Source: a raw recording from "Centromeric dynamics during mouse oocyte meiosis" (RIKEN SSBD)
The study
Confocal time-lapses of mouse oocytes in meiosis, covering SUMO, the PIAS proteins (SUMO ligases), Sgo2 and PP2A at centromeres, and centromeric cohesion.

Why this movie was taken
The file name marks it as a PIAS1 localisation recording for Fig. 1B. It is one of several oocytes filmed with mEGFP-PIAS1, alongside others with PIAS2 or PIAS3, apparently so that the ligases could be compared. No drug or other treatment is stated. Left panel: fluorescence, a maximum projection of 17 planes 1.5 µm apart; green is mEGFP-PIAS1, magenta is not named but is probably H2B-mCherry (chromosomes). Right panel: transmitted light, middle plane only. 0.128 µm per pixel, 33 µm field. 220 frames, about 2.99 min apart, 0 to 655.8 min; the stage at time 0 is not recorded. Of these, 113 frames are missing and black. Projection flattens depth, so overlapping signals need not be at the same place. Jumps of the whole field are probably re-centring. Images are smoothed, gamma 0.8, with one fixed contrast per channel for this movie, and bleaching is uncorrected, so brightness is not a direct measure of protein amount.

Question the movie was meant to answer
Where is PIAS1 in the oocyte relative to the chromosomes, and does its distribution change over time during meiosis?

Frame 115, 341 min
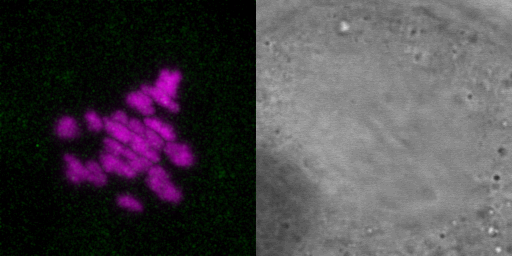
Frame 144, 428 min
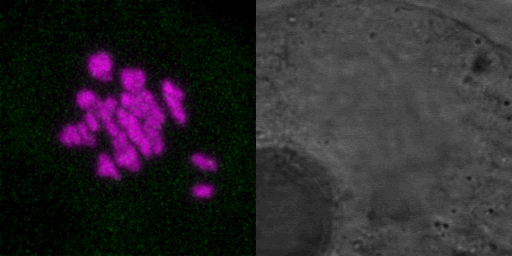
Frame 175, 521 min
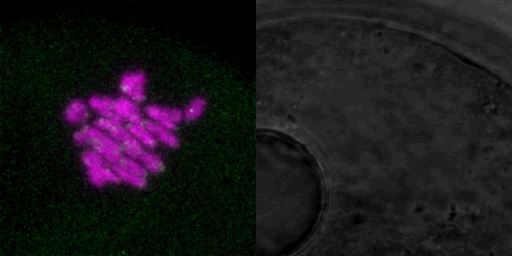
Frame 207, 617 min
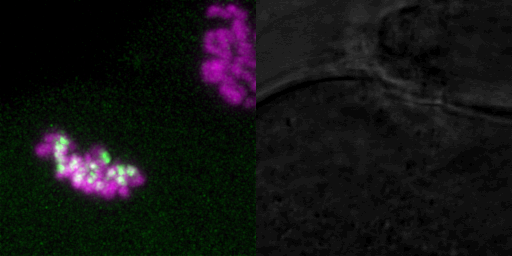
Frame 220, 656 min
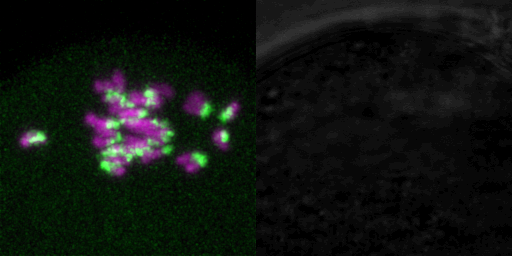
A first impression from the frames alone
PIAS1 rebinds chromosomes more than an hour before the homologues separate. Seen: PIAS1 is undetectable on the bivalents through mid metaphase I, weakly above cytoplasm from about 449 min, clearly speckled at 521 min and brighter at 542 min. The plate splits only between 521 and 527 min. Inference: rebinding does not need homologue separation or cohesion loss, and probably starts before most of the CDK1 activity is lost. It could mark a slow phosphatase rise or early, partial cyclin B1 loss before anaphase. It would place a SUMO ligase on chromosomes while they are still joined. Growing reporter supply is the main alternative.

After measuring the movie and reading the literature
PIAS1 returns to chromosomes before they separate
In two of three dividing mouse eggs, a tagged enzyme that attaches the small protein SUMO began to gather in spots on the paired chromosomes about an hour before the pairs split, although most of it arrived after the split.

Tests that could not be run come first: no CDK1, cyclin B1, separase or cohesin reporter was filmed, endogenous PIAS1 was not stained, there is no centromere marker, and the raw planes are unavailable. One replicate, L13, came out against a clear repeat.

PIAS1 is a SUMO ligase; the SUMO pathway is reported to help hold sister centromeres together after the first meiotic division. The claim is that tagged PIAS1 returns to chromosomes well before homologues separate. It holds clearly in 2 of 3 dividing oocytes.

In the main oocyte, green on the bivalents is 11-15% above surrounding cytoplasm until 100 min before the split, 28% at -75 to -50 min, 46% at -50 to -25 min, and 98% on the last intact plate. Displacing the chromosome outline into cytoplasm never matches it in 14 of 14 frames of the last 100 min, but always can in the 16 earlier ones. Discrete spots are secure only in the last 50 min (6 of 6 frames). Fits put the start near -80 min, with wide intervals. L5 repeats this: 14 of 16 late frames beat the control, against 0 of 10 earlier, with spots on an unseparated plate. L13 shows only a diffuse rise, from 6% below to about 20% above its bright cytoplasm, and no frame beats the control. L1 never divides and is not a test.

Magenta stays flat, so bleed-through and compaction do not explain the rise. Maximum projection could inflate it, but displaced outlines on the same projections do not rise in main or L5; in L13 projection and depth could be the whole effect. Cytoplasmic reporter grows 1.28- and 1.39-fold, much less than the chromosome excess, so proportional supply fails; cooperative binding remains possible.

Specificity is only partial. PIAS3 chromosomes carry a steady excess that creeps from 0.25 to 0.35, and PIAS2 rises diffusely in the last 25 min. Late-metaphase loading may thus not be unique to PIAS1, but one oocyte of each was examined. Spot position was also tested and is uninformative, so I no longer say centromere-proximal.

Homologue separation is not needed for binding to begin. Cohesion loss and cell-cycle cause are untested. Published sensor data place CDK1 decline in the final hour before polar body extrusion, so onset lies around or just before it, and the steep phase overlaps it. The ordinary reading is rebinding as CDK1 falls, since the last metaphase level is only 20-30% of that 30-60 min later.

The likely source, Ding et al. 2018, could not be opened; its Fig. 1B may show this. No opened paper describes it. I rate it a real but modest refinement of timing.

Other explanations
1. Growing reporter supply. For: the ring rises 1.28-fold (main), 1.39-fold (L5), 1.07-fold (L13), and green is still rising when spots grow. Against: excess rises roughly 7-fold (main) and 8-fold (L5) as a fraction of the ring over the same period. Proportional supply is rejected for main and L5; cooperative binding of a newly made reporter is not. About 0.15-0.2.
2. Projection or depth. A maximum over 17 planes raises values where signal is bright or the spindle moves nearer the surface. Against, in main and L5: flat magenta, displaced masks on the same projections, a tight-ring repeat, and discrete spots. For, in L13: the rise is diffuse and the spindle approaches the cortex, so there it could be the whole effect. <0.05 for main and L5, about 0.4 for L13.
3. Bleed-through of the chromosome label: magenta flat. <0.02.
4. Early separase activity or partial cohesin loss. Not imaged. PMC12017502 reports start up to 1 h early only when both inhibitory pathways are disrupted. About 0.1.
5. More SUMO or a changed docking site on chromosomes. Not testable here. About 0.1.

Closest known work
Nearest opened paper: PMC12436617 (opened by keyword), which cites Ding 2018 for the requirement for SUMO and PIAS after anaphase I. Same: PIAS and the MI-MII transition in mouse oocytes. Different: no PIAS timing. What is left as new is only the timing of reporter binding, starting about an hour before the split in 2 oocytes.
- Ding et al. 2018 (no PMC id found, NOT opened): probably the same movies; may already show this.
- PMC6416240 (opened by keyword): CDK1 activity timing; no PIAS.
- PMC12017502 (opened by keyword): separase, SGO2, securin, cyclin B1 timing; no PIAS.
- PMC11496499 (opened by keyword): SUMO-2/3 on chromosomes with Aurora B at pre-MI and MI; no PIAS1 time course seen.
- PMC8206635 (opened by keyword): review, SUMO2/3 centromeric at MI and MII; PIASy in embryos only.
- PMC9194678 (opened by keyword): SUMO in oocytes, cites Ding 2018; no PIAS dynamics seen.
- PMC1762334 (opened by keyword): PIASgamma needed for timely anaphase in human cells; other family member and cell type.
- PMC4268692 and PMC5222697 (abstracts only): PIAS or SUMO on metaphase chromosomes in C. elegans.

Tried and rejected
- Centromere-proximal location, which I first favoured from images: the brightest 5% of chromosome pixels are not clearly nearer or farther from the chromosome edge than average (distance ratio 0.99-1.15 in main, 1.06-1.26 in L5, last 75 min) and have average H2B (0.99-1.02). There is no centromere marker, and this 2D test is weak. Claim dropped.
- L13 as a full replicate: 0 of 15 frames in the last 100 min beat the control for mean or SD, and granularity has no trend (Spearman -0.26, p=0.4). Its broken-line onset (-140/-120 min) is not trusted.
- PIAS3 as a clean negative: chromosomes exceed all displacements in every frame from -175 min (58 of 58), with excess going from 0.25 to 0.35; spots do not grow significantly before the split (p=0.1).
- PIAS2 as a clean negative: excess rises from about 0 to 0.22 in the last 25 min, without spots, and disappears at the split.
- L1 as a control: PIAS1-poor chromosomes at 530-646 min exclude filming time alone, but it is only ~2 h after GVBD.
- Bleed-through, hot pixels, proportional supply and chance overlap: rejected for main and L5.

